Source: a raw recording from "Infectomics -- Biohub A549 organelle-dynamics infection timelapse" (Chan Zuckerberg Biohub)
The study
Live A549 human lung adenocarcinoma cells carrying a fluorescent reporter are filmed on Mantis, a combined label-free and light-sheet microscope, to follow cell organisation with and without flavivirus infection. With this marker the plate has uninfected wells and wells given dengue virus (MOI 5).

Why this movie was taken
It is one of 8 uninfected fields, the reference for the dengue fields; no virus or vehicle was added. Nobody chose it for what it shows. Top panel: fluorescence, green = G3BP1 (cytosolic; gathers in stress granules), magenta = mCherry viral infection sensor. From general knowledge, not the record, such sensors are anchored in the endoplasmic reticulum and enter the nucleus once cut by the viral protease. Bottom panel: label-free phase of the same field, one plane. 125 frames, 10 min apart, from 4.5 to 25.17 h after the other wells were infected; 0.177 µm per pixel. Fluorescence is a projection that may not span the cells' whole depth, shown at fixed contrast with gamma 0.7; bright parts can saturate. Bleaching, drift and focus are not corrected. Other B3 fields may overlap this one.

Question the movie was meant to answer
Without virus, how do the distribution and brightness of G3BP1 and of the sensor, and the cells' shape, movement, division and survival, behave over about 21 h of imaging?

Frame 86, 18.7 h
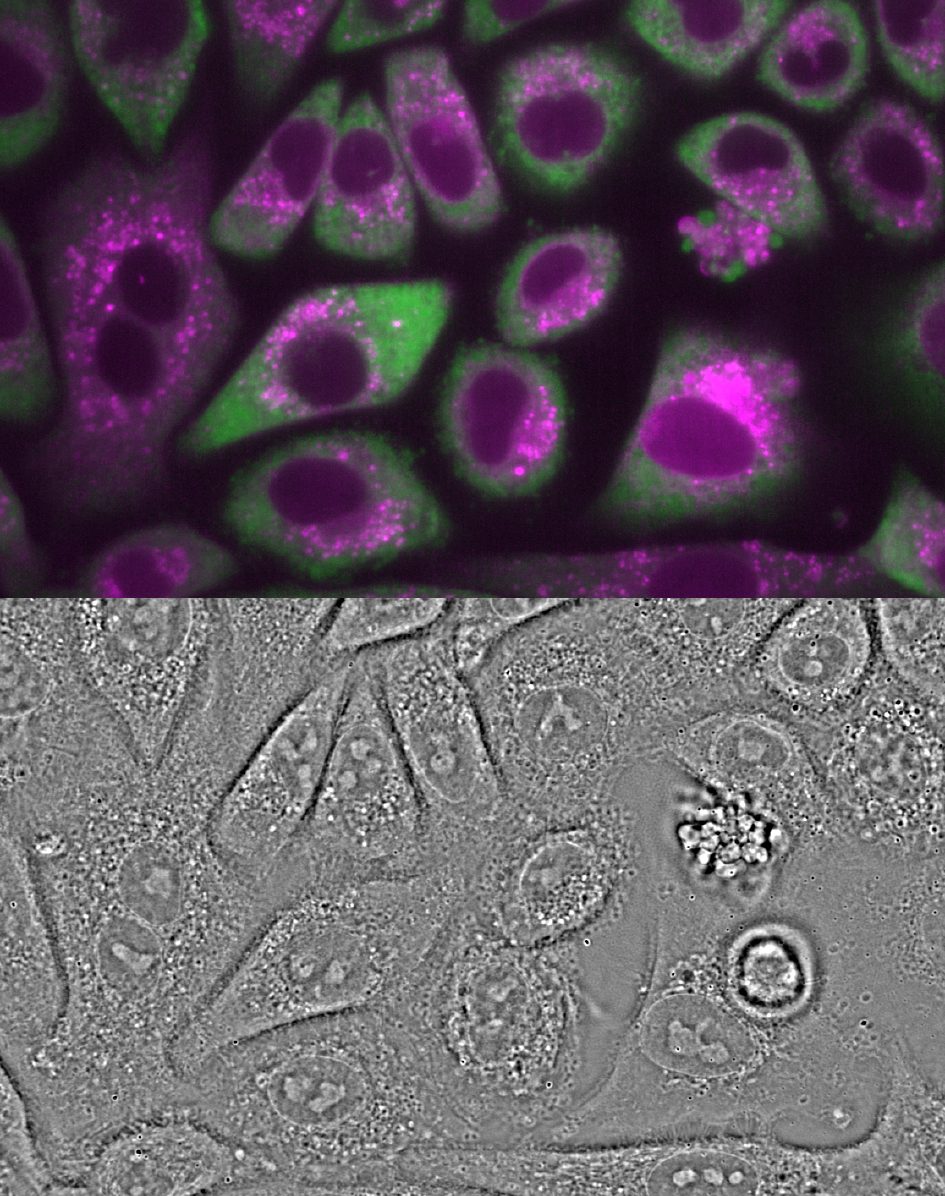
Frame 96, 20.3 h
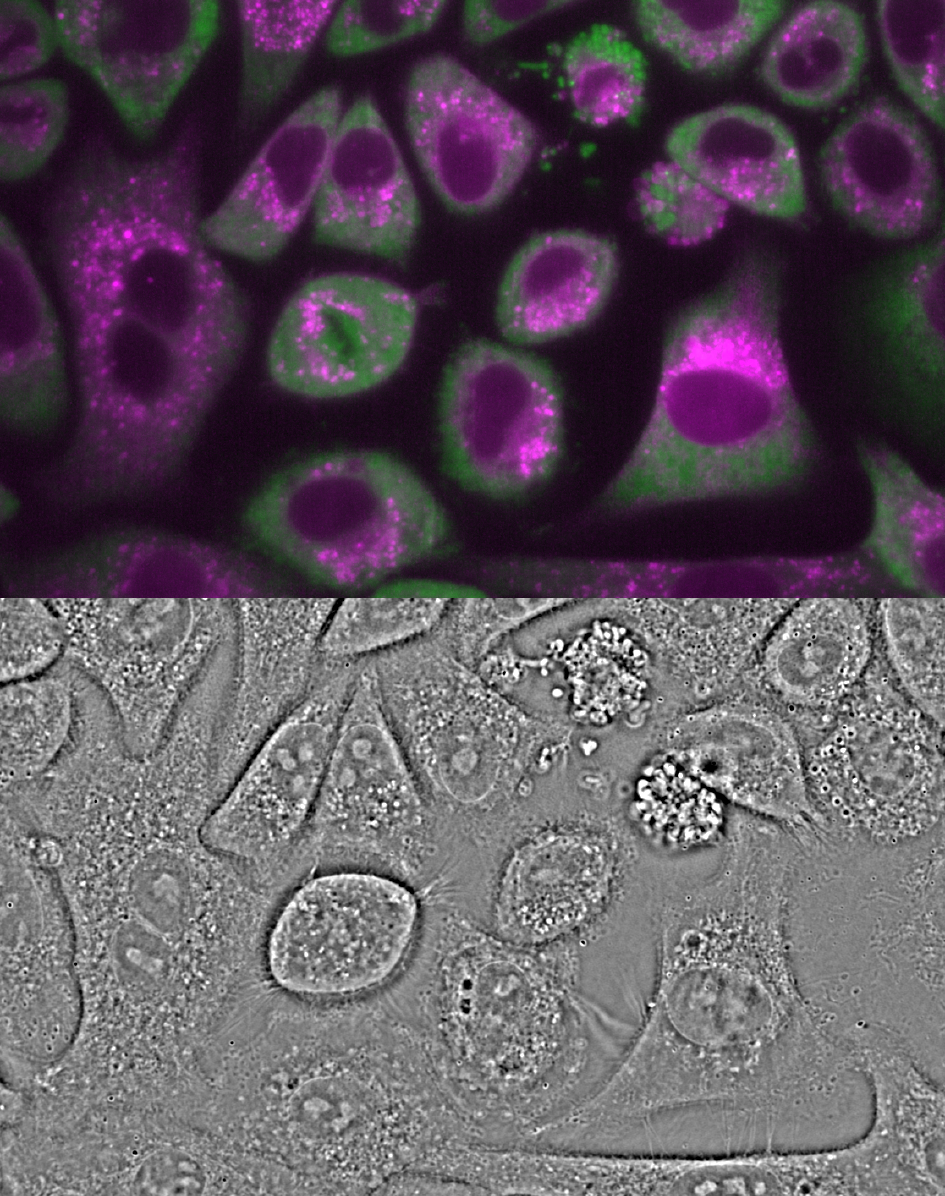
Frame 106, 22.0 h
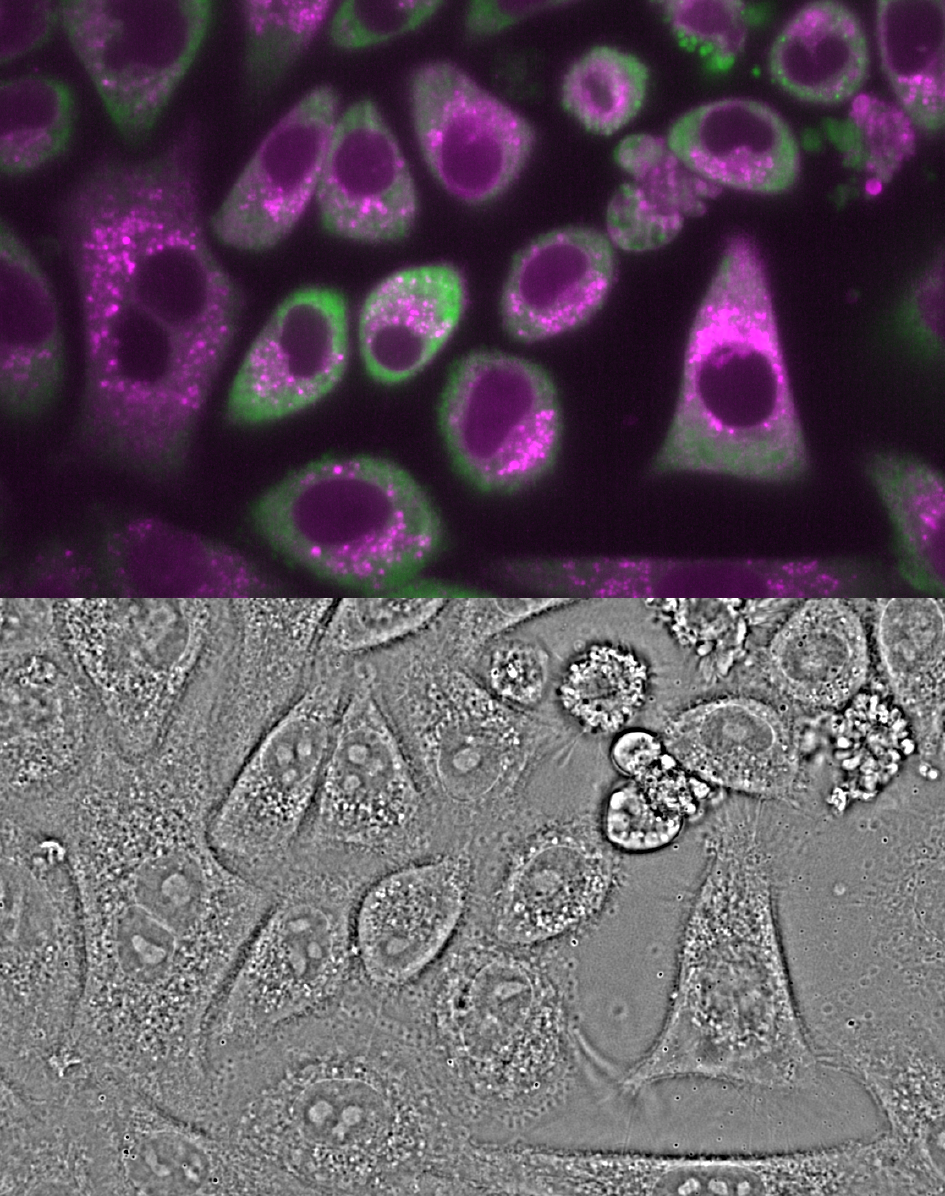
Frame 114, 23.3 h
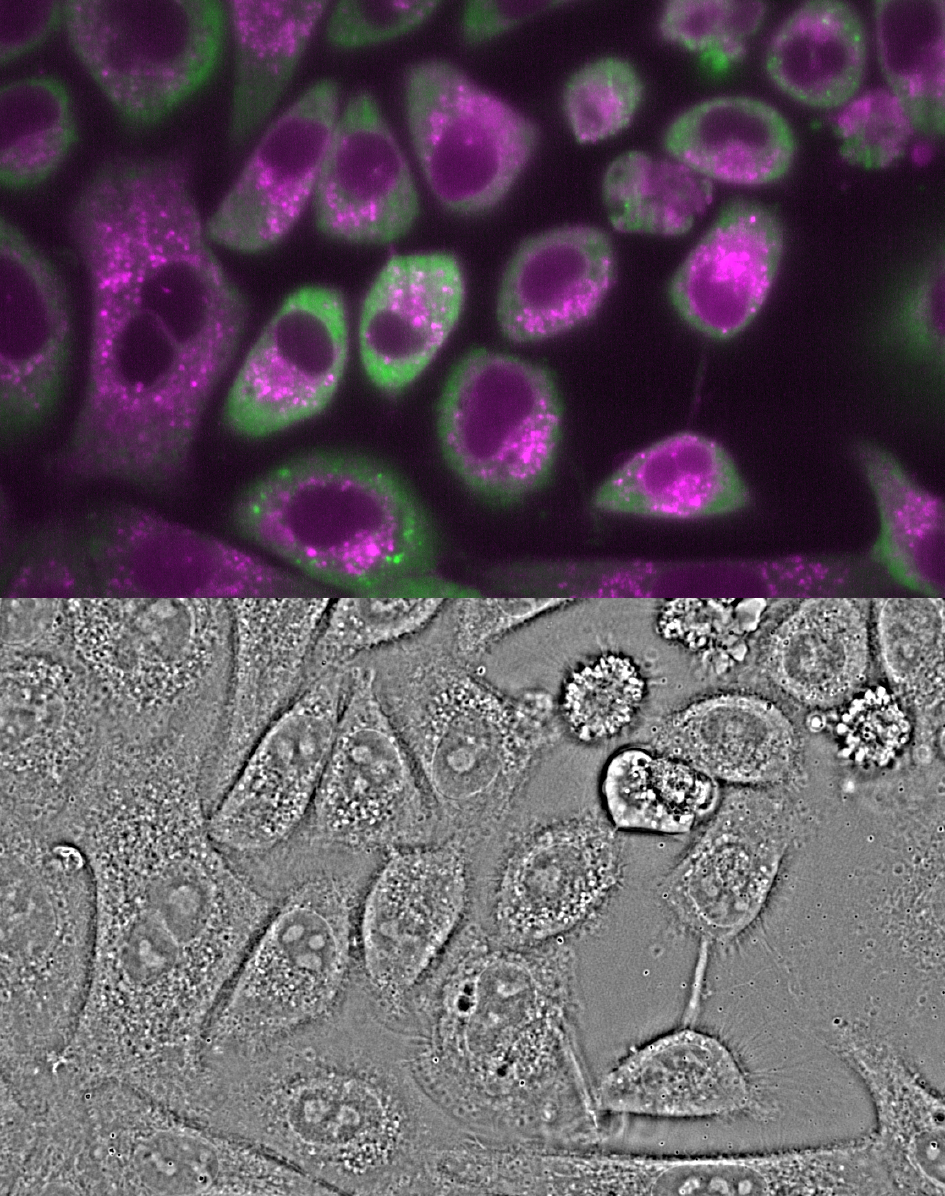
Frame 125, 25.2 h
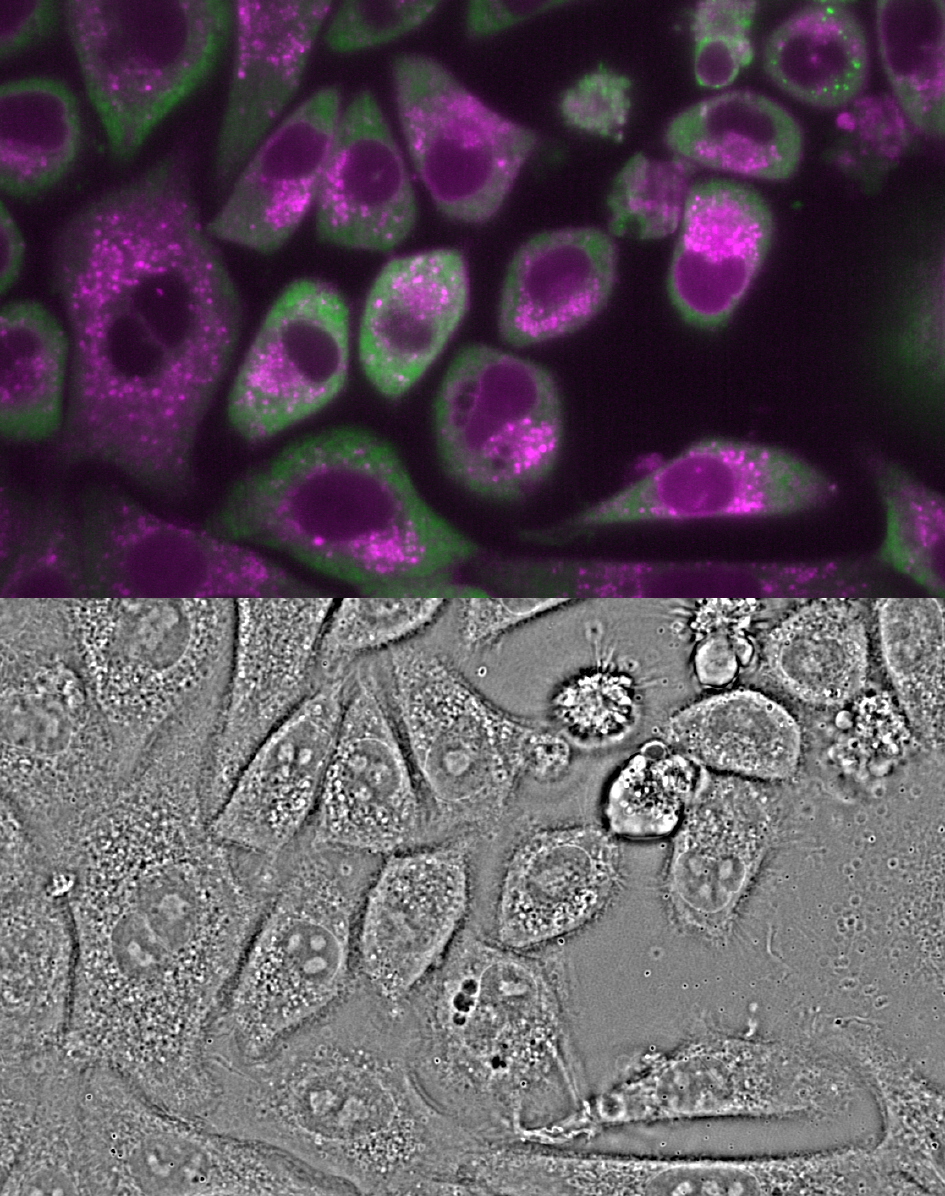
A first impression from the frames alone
Uninfected cell makes G3BP1 foci within about 10 minutes and clears them in about two hours. Frames: G3BP1 is smooth at 22.0 h. Bright discrete foci are present by 22.2 h, about twenty by 22.5 h, and gone by about 24.3 h, while the cell stays spread with an intact nucleus. They lie mainly on one side of the nucleus and phase shows no matching folds. Established: stress granules can form within minutes and dissolve on recovery. Inference: this is one stress-and-recovery cycle without virus, possibly triggered locally because neighbours stay smooth. It sets a false-positive background for scoring granules in dengue wells.

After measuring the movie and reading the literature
Uninfected cell briefly forms G3BP1 granules, then recovers
One human lung cancer cell that was given no virus filled with bright G3BP1 granules within ten minutes, lost them over about two and a half hours and survived; two other living uninfected cells in the same well formed granules that had not cleared when filming ended.

Not tested first: no second granule marker, RNA stain, drug test or z-stack was available, so the identity of these foci as stress granules is inferred and their cause is unknown.

What is seen: in one spread, living A549 cell in a well given no virus, G3BP1 is smooth at 22.0 h. Ten minutes later it holds 16-18 foci, and at 22.3 h 25-31. They become fewer and larger, up to about 2.5 um, hold some 8% of the cell's G3BP1 at peak, and are essentially gone by about 24.7 h. They match no phase structure, and the sensor is not raised in them during most of the episode. Neighbours in the same frames do not change, which speaks against focus; a projection that omits depth could still hide or reveal some foci.

The count is small: 1 cell in 1 of 5 uninfected movies completed the cycle. Two more living cells, one elsewhere in this field and one in another field of the same well, formed foci that had not cleared by the end. Three uninfected fields showed none on nine sampled frames each, with some candidates not inspected. So 'neighbours stay smooth' holds locally but not for the field. The foci also surround the nucleus, with only a weak gap-side bias.

Stray infection is the main rival. In two dengue granule cells the nuclear-to-cytoplasmic sensor ratio is about 1.3-8; the target stays at 0.53-0.65 and the B3_001000 cell at 0.61-0.66. For the upper-right cell the reading is noisy, 0.64-1.18, so infection is less firmly excluded there. One dengue cell also gains and loses foci in about an hour, but a field-wide focus or brightness lapse at frame 75, seen in the uninfected movies, falls within its clearance.

Several measurements do not support a stronger story. The nuclear dip is 22% by one threshold but barely below an earlier value by another; the sensor rise is partly shared by a cell without foci; and diffuse G3BP1 does not return cleanly after dissolution. A neighbour rounds for mitosis at onset, 72 um away, a single coincidence.

The nearest paper opened shows A549 G3BP1-GFP cells forming granules within minutes of a chemical and partly clearing them in 2-4 h. What remains new is only that one cell did so with no added stressor. The use is practical: uninfected wells on this plate can contain granule-positive cells, so granules alone should not be taken as infection; pair them with nuclear sensor signal and measure the background rate, which I did not.

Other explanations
1) Stray infection of well B3 (about 7% for the target). Against: nuclear/cytoplasmic sensor ratio 0.53-0.65 in the target and 0.61-0.66 in the B3_001000 cell, against 5.2-8.2 and 1.3-1.8 in two dengue cells around their granule episodes. For, or unresolved: the upper-right cell reads 0.64-1.18 with hand-placed positions (its tracked nuclear signal only rose 0.12 to 0.16 and fell), so infection is less firmly excluded there; one very bright-sensor cell in the main movie has clear nuclear signal at frames 70 and 100, though its nucleus is dark at 106; the sensor may lag early infection.
2) Folds, debris, vesicles, bleed-through (about 4%). Against: phase and red statistics and the perinuclear position. One phase plane cannot exclude all.
3) Other G3BP1 condensates, paracrine or osmotic (about 10%). For: fast onset. Against paracrine: those cleared within 20 min after removal, these took over 2 h; but persistent signal would also prolong them. Against osmotic: two other granule cells show no clear nuclear shrinkage, and diffuse G3BP1 fell where volume loss should concentrate it.
4) Trigger by a neighbour rounding for mitosis at frame 107: coincident in one frame, 72 um away centre to centre; n = 1, untested.
5) Projection or focus: the projection may omit depth, so foci could move into or out of it. Against: about 18 foci appear together while texture and neighbours in the same frames are unchanged. Not fully excludable without the z-stack (about 3%). Display gamma and saturation exaggerate brightness but not appearance or loss; no averaging was applied.

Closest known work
Nearest: PMC12978184 (passages opened): A549 G3BP1-GFP knock-in cells form granules within minutes of TMTD and partly clear them over 2-4 h after washout. Same line, similar reporter and recovery time; differs in chemical induction and population scoring. PMC8976915 (passages opened): uninfected bystander cells form G3BP1 foci within 10 min of infected-cell supernatant and lose them within 20 min of its removal; known trigger, faster clearance. PMC13497286 (passages opened): live G3BP1-GFP every 10 min for about 22 h with mock wells; its mock counts may contain such events, but the passages read describe none singly. PMC11649789 and PMC10686833 (abstract openings only): granules after lysosomal or endomembrane damage. PMC7948973 (abstract opening only): hyperosmotic condensates. PMC6399301 (abstract opening only): circadian variation in granule formation. Left as new: only that one cell ran the cycle with no added stressor; no new mechanism.

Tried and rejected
First spot script returned nothing, rewritten. Field-wide counts are nonspecific: 3-60 strong peaks per sampled frame in uninfected fields and up to 120 in dengue; the same detector does find the visible dengue granule cells. Nuclear tracking failed for most comparison cells, and the one without foci that held drifted 282 to 169 um2, so nuclear shrinkage is not claimed as a result. Stage jump rejected. Gap-side restriction rejected. Distances to the dividing and blebbing cells use hand-placed positions. Cell totals, onset against light dose, and onset against nearby deaths were not tested.

